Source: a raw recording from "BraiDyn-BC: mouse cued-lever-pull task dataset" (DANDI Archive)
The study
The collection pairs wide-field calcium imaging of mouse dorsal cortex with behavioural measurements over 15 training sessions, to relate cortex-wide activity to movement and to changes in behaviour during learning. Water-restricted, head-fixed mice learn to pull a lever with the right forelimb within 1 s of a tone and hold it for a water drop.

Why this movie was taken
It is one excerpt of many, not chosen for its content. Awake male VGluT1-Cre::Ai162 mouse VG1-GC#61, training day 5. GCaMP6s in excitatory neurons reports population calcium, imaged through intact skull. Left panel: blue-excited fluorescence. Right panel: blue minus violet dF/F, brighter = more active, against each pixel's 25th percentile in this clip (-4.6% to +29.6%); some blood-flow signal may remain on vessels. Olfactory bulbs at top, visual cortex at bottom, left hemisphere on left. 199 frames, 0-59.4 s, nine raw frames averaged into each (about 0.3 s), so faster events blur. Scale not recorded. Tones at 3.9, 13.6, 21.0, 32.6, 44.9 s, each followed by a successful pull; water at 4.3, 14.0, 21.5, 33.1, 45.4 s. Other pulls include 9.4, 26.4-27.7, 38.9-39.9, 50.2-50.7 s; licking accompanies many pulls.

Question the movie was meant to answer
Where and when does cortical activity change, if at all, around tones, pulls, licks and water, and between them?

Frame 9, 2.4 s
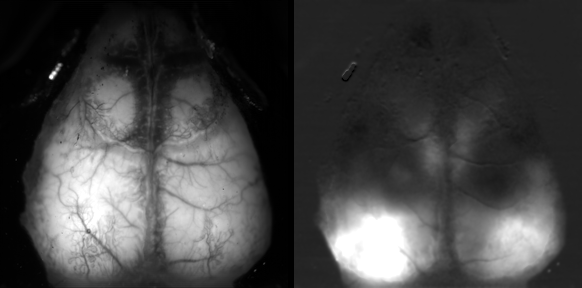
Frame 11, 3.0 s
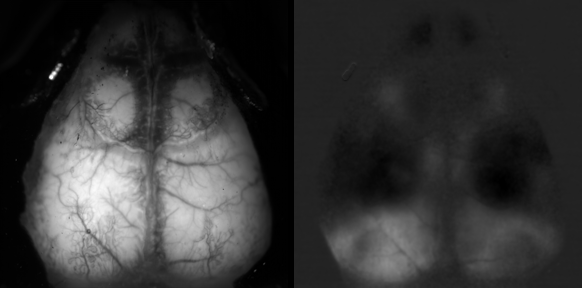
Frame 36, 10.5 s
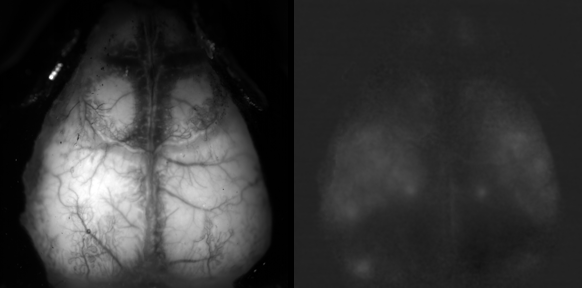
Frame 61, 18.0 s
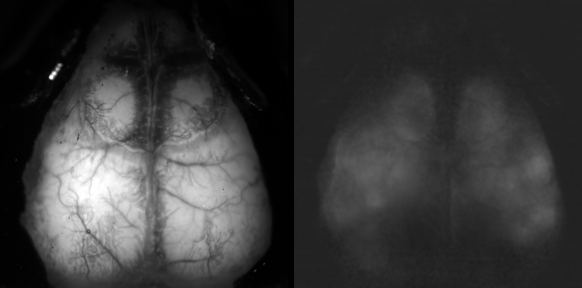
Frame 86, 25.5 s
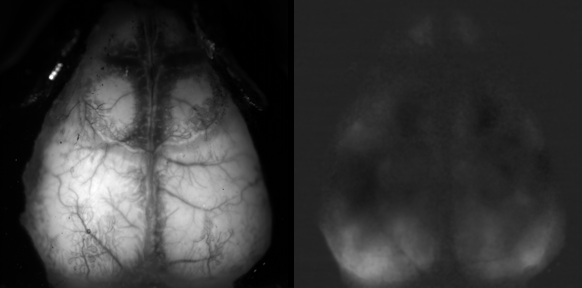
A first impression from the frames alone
A repeated sequence: visual bout, brief paired frontal rise, deep somatosensory shutdown. After the 2.4 s bout, weak paired frontal activity appears at 2.7 s and somatosensory cortex reaches the display floor at 3.3-3.9 s. After the 42.6 s bout, paired frontal foci appear at 42.9-43.2 s and the floor is reached at 43.5-44.1 s. The order and spacing are alike 40 s apart. At 58.5-59.4 s the sequence seems to start again: medial patches reach into frontal cortex and left somatosensory cortex darkens, but the clip ends. Lateral somatosensory cortex goes dark while a midline strip and medial visual cortex are spared, and the dark region has a sharp posterior edge at 43.8 s. The notes describe the pieces separately. I infer a stereotyped cortical event in still animals, perhaps an offline state in sensorimotor cortex triggered by, or sharing a cause with, the visual bout. Delayed blood-volume change is the main alternative. Two full examples and one partial one are few.

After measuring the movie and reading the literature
Visual burst, then touch-cortex dip, in few cases
In one mouse, 3 of 11 strong bursts in visual cortex over two sessions were followed about 1.2 seconds later by a deep dip in the touch-sensing areas of both hemispheres; what links the two is untested.

In this mouse, strong bursts of visual cortex are followed by a deep dip of somatosensory cortex in 3 of 11 cases: 2 of 6 in this clip and 1 of 5 in a session five days earlier. The first reader's two examples are real, but the implied rule is not. A fixed bout definition gives 2 of 8 bouts followed by a lull in this clip, no better than chance (p = 0.16). The tests that would establish a cause, eye video, pupil, LFP and the recording after 59.4 s, could not be run.

The two examples are striking. Visual signal peaks at 2.4 and 42.6 s, anterior medial cortex brightens within 0.3 s, and somatosensory cortex reaches the lowest values of the clip 1.2 s after each peak (-4.3 and -4.5%). Outside visual cortex the sequences match frame for frame, r = 0.74-0.93. The frontal peaks are not at one place, and visual cortex itself falls low in the first lull.

Processing does not explain the dip. Blue fluorescence alone falls 4.5 to 5% laterally; the violet correction deepens the dip only medially. The outlines at each burst are a whole-frame shift of 0.1-0.24 px, perhaps because registration used blue images, and it is near zero at the troughs. Averaging to 0.3 s blurs the visual-frontal order but not a 1.2 s lag. The excerpt ends before the third burst's outcome, with somatosensory cortex at -1.2%.

Day 2 of the same mouse has one clear repeat at 1.2 s, beating the 95% level of random windows (0.92 vs 0.89). The apparent second, at 42.0 s, fails that control, and its lull map differs (r = 0.02 and -0.15). Bouts on day 2 are followed by lulls more often than chance (5 of 10). The other four clips show no excess by count. Earlier tests disagree as well: pooled troughs are deeper after bouts (p = 0.006, grouped after viewing), yet hand-picked bouts on day 2 show no fall (p = 0.65).

Both lulls occupy the quietest load bins, and load tracks somatosensory minimum (rho 0.60). Pulling between trials delays the tone, so the task creates quiet waiting. I favour a shared quiet state over a triggering burst; plain absence of movement drive is close behind. 'Offline' is untested.

The paper does not describe this in the passages I read. The nearest paper I opened reports spontaneous fluctuations at quiet rest (PMC10592480); the order, in one mouse, is what remains new.

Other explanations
1. Ordinary lack of movement drive while waiting, visual bouts coincidental. About 0.35. For: load correlation; pulls between trials delay the tone; fixed-rule test at chance here. Against: still bins at 24-26 and 48-50 s (load 0.4) reach only -0.3 and -1.6%. Bouts within 3 s before 3 of 5 and 5 of 8 tones are not significant (p = 0.11, 0.08).
2. Blood volume or violet subtraction as sole cause. About 0.05. Blue alone shows the fall in the main clip and at 2.4 s on day 2 (-4.1%).
3. Motion or registration. About 0.03 for the lull: shift near 0 at the troughs. Registration was estimated from blue images only, so bright visual cortex may bias it; real sub-pixel movement is not excluded.
4. Visual input, eye opening or saccade causing the burst, then cross-modal inhibition. About 0.15, overlapping the others. Eye video was not available. Flashes under anaesthesia gave no comparable deep lull, but slow waves dominate.
5. Epileptiform event with after-suppression. About 0.05. Bursts are large (above 10%) and last 0.3-0.9 s at half height. Against: the paper reports no aberrant short large events; published ones are mainly anterolateral.
6. Sleep-like off-period. About 0.1; untestable here.

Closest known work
PMC10592480 (opened, passages) is nearest: awake mice at quiet rest show strong spontaneous fluctuations across regions including visual and lateral somatosensory cortex, with frontal-posterior desynchronisation. What is left as new: a specific order, visual burst then somatosensory dip after about 1.2 s, in 3 of 11 bursts of one mouse.
PMC9876570 (opened, passages): awake hippocampal ripples with widespread voltage deactivation, strongest in retrosplenial cortex. Differs: ripple-locked, sub-second; here the midline is relatively spared.
PMC5883328 (opened, passages): arousal depolarises then hyperpolarises V1 and only hyperpolarises barrel cortex. Differs: tied to running or pupil dilation; here body load is low.
PMC12894671 (opened, passages): spontaneous 5-Hz V1 bouts (median 540 ms) with retrosplenial co-activity. Differs: 0.3 s frames cannot show 5 Hz; no somatosensory lull in what I read.
PMC9631115 (opened, passages): learned visual responses in secondary motor/cingulate cortex that depend on visual cortex. Differs: stimulus-evoked.
PMC5604087 (opened, passages): aberrant GCaMP events, see rivals.
PMC12632314 (not opened, abstract): induced ON/OFF periods in awake mice; differs: optogenetic.

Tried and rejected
Registration and haemodynamics as sole causes of the lull. First shift script failed. Lagged correlation of visual with somatosensory signal in the main clip: -0.09 to 0.14. Reversed-template control was badly designed; replaced by random windows, which removed the claim that 42.0 s on day 2 is a repeat. Post-bout circular shifts with hand-picked bouts replaced by a fixed rule. Bouts as predictors of tones: not significant. In another awake mouse (rec_16131079) a looser rule found falls to -6.0, -6.8 and -7.1% after bouts at 29.1, 34.5 and 49.5 s, but by the fixed rule it is at chance, and visual and somatosensory cortex rise and fall together there (r = 0.50). ROIs in other mice were hand-placed. Raw 30 Hz data, eye video and LFP could not be opened. Ten keyword-limited literature searches.

